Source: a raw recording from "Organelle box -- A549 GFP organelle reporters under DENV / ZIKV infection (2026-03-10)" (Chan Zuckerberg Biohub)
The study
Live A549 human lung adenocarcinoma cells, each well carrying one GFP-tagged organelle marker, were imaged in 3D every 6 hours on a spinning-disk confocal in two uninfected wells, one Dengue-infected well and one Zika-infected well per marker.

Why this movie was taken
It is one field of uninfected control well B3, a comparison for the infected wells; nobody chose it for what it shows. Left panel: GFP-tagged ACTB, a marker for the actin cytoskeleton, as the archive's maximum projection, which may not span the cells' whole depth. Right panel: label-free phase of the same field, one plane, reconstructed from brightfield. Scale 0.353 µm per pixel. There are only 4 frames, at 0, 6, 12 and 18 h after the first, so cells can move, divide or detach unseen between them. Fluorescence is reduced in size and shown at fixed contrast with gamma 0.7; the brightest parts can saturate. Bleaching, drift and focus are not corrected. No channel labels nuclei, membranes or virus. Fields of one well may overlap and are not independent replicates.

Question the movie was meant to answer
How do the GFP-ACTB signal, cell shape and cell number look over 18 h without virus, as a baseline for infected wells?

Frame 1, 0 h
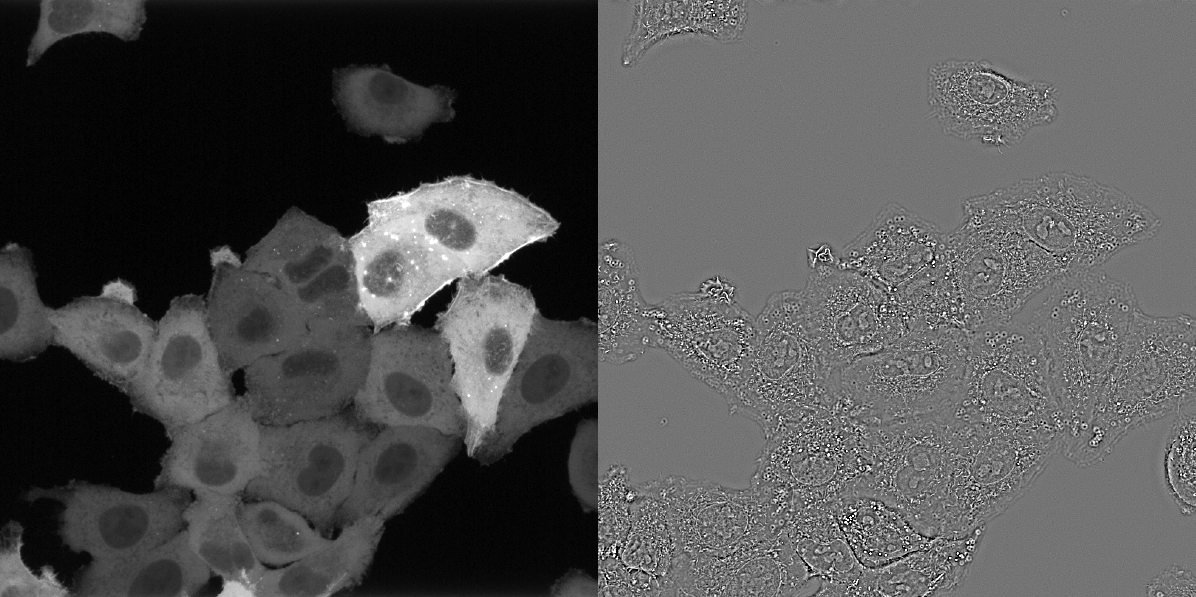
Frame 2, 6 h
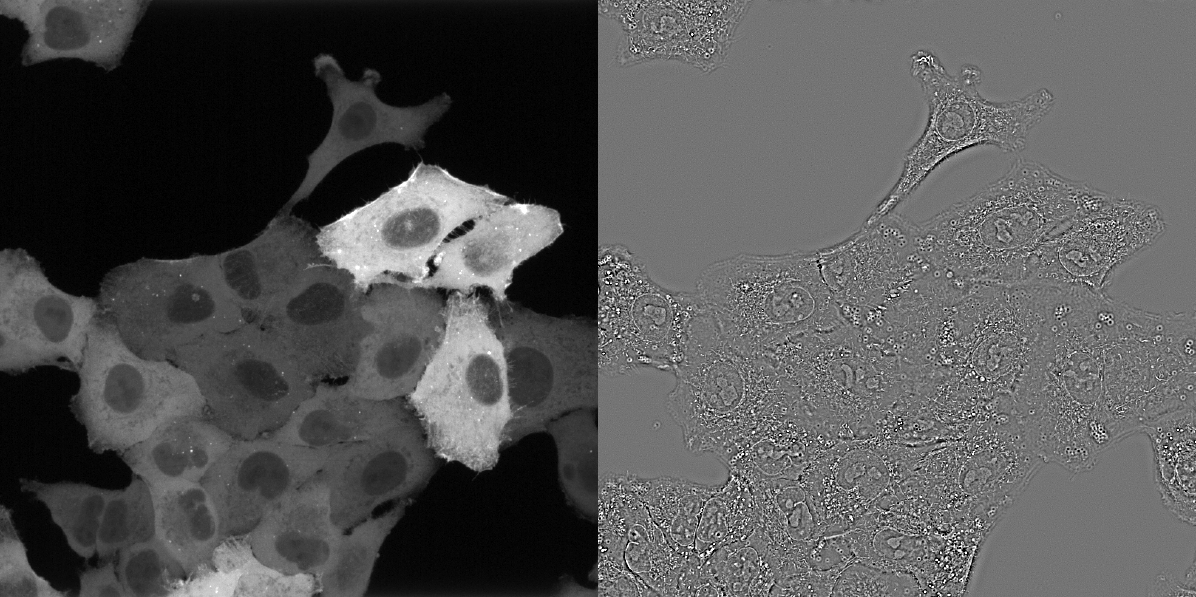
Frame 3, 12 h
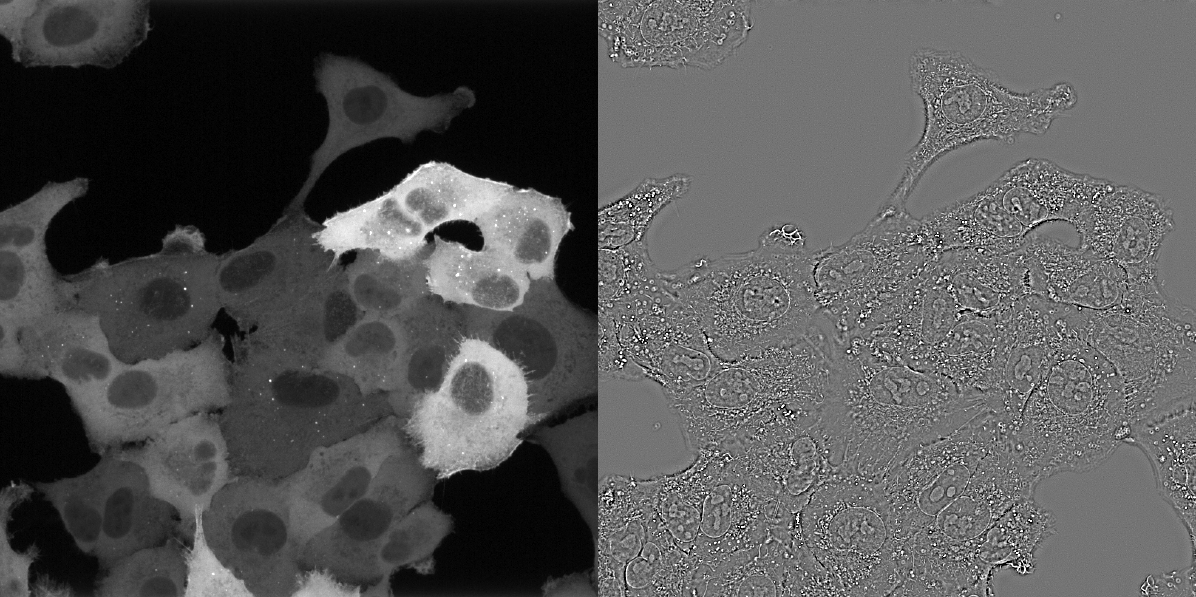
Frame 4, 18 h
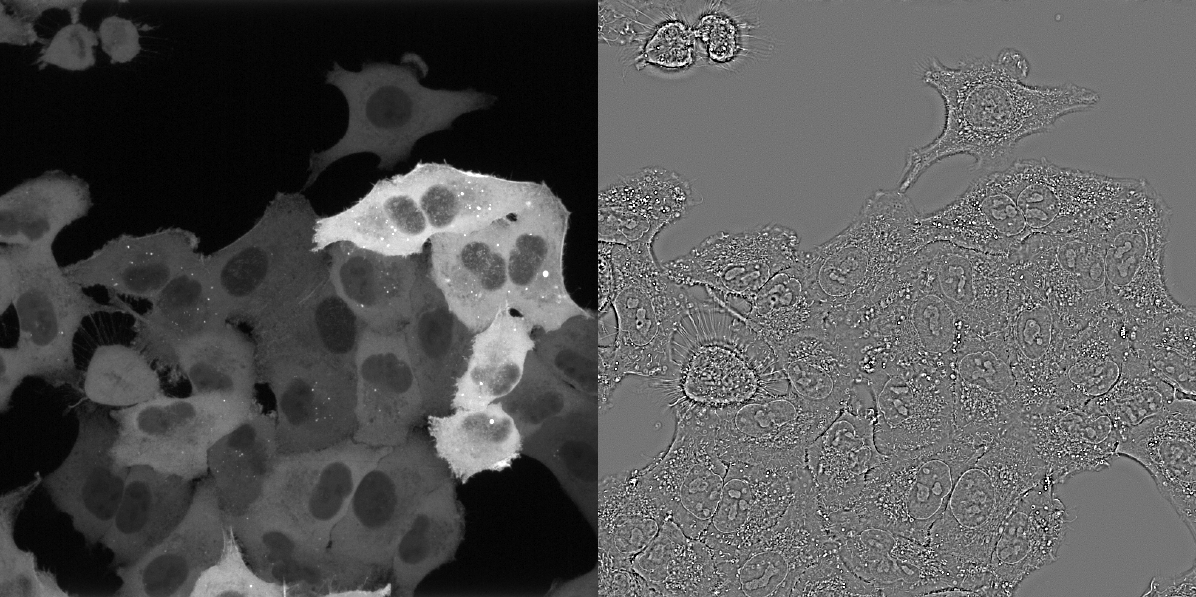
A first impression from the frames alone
Two likely sister cells may both have become binucleate within one generation. At 6 h two bright cells have one nucleus each. By 12 h the group has four nuclei. At 18 h these lie as two close pairs, each in cytoplasm with no visible border, while a sharp brightness step still separates one pair from the other. Two failures in neighbouring, similarly bright cells would suggest a shared cause, such as excess tagged actin or an inherited defect, rather than chance. Actin and myosin drive the cytokinetic ring, so a tagged-actin effect is plausible but not shown. If real, it would matter for using this line as a baseline. Against a simple dose effect, the bright cell just below forms two well separated bodies by 18 h.

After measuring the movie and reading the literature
Two close nuclear pairs; failed division not shown
Two neighbouring bright lung cancer cells each went from one nucleus to two closely placed nuclei within 12 hours, but these images cannot show that either cell failed to divide, because borders between cells can go unseen in them.

The test that would decide whether these cells failed to divide, a membrane border between each nuclear pair, could not be run. There is no membrane label, only a GFP maximum projection and one phase plane, and frames are 6 h apart. My substitute, a seam detector, missed borders that I can see, so it says nothing about absence.

What is seen: 2 of 2 bright cells have one nucleus at 0 and 6 h and a pair by 12 h. Brightness assigns each pair to its mother: about 720-760 and mostly 585-730 at 6 h, then about 720-780 and 500-565 at 18 h, with a sharp step. Two mitoses within 6-12 h are a confident inference. Kinship is not shown.

The pairs behave differently. The top nuclei stay 10-13 µm apart. The lower ones are about 22 µm apart at 12 h and 12-15 µm at 18 h. That fits daughters that moved apart and met again, though a late reopening is possible.

Can a border hide here? Once, apparently yes: in A3 field 9, two cells with a visible border at 6 h lie at 12 h as close nuclei with none visible (identity inferred). In the main movie I followed 3 dim pairs, probably sisters. Two moved apart; one stayed 9-15 µm apart for 12 h and showed a cleft only at 18 h. The raw excerpt could therefore produce the missing borders, since projection can merge overlapping edges.

Evidence against this ordinary reading: none of the 3 dim pairs stayed close without border sign to the end, while both bright pairs did. Top-pair cytoplasm is smooth beside the nuclei, and GFP does not dip between the lower nuclei at 12 h. With numbers this small I keep about 40 % for a binucleate top cell, 25 % for the lower and 15 % for both.

A tagged-actin cause is untested, not refuted. It is not supported by the third bright cell, equally bright at 6 h (575-608), which gives two separate bodies, or by two persistent multinucleate-looking cells elsewhere that are dim (40-59 and 52-130), one of them in the Dengue well. No rate was measured.

The archive has no paper and none was found. The nearest paper opened, PMC11755469, describes neighbouring adherent cells mistaken for binucleate ones; PMC6039982 reports abnormal divisions in toxin-treated A549 cells. Nothing new is left standing beyond a candidate for the archive's 3D and virtual membrane data. I claim only these two cells, and put both failing from a shared cause at 3 %.

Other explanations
1. Both failed, without a shared cause (about 12 %). For: no visible border, 2 of 2; multinucleate-looking cells persist 0-18 h elsewhere (1 control cell with three nuclei, 1 cell with two in the Dengue well). Against: lower nuclei were far apart at 12 h; no membrane test.
2. Top failed, lower divided (about 25 %). For: top pair stays close and smooth. Against: only one 6 h interval.
3. Lower only failed (about 10 %), including reopening of an unsevered bridge or fusion. For: far apart, then together without a border. Against: abutting daughters look the same.
4. Both failed through a shared cause, tagged actin or inherited defect (about 3 %). For: in this movie 2 of 3 followed bright mothers gave close borderless pairs against 0 of 3 dim ones, too few to test. Against: the third bright mother is as bright as the lower pair's mother (575-608 at 6 h; 556-565 at 12 h) and gives two separate bodies at 18 h (about 690-740 and 585-650); the two persistent multinucleate cells elsewhere are dim (40-59 and 52-130). Kinship is unseen.
5. Display or saturation artefact: excluded for the nuclear count because phase and GFP agree. Projection artefact for the missing border: not excluded, and part of the best reading.

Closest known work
PMC11755469 (opened at passages), the nearest: two neighbouring mononucleate adherent cells can be mistaken for one binucleate cell. Same pitfall; differs in using fixed lens cells with DNA and cytoplasm stains in a micronucleus assay. Nothing beyond this pitfall is established as new here.
PMC6039982 (opened at passages): A549 pedigrees, with resemblance between sisters and mitotic abnormalities that may lead to failed cytokinesis under a toxin. Same line; differs in toxin exposure and in no tagged actin.
PMC5438690 (abstract opening only): more binucleate cells in tumour spheroids. Not opened; other lines, 3D.
PMC4910772 and PMC5355243 (abstract openings only): live imaging of induced binucleation. Not opened.
No paper tying GFP-actin dose to binucleation was found (titles and abstracts only).

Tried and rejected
Seam detector: failed its positive controls, negatives discarded. A dim pair at (350,490) at 12 h, which I first took as a sister control gaining a border, is dropped: a GFP step is already visible at 12 h and it may be two neighbours that met. The idea that two neighbours in A3 field 9 repeat the double event is dropped: one pair there is probably two earlier neighbours. My first GFP reading of the bright cell below (361) probably hit its nucleus and was remeasured. Automatic nuclear masks leaked or shrank in places. Followed pairs were picked by eye, not sampled. Four listed movies were not opened (limit of five).

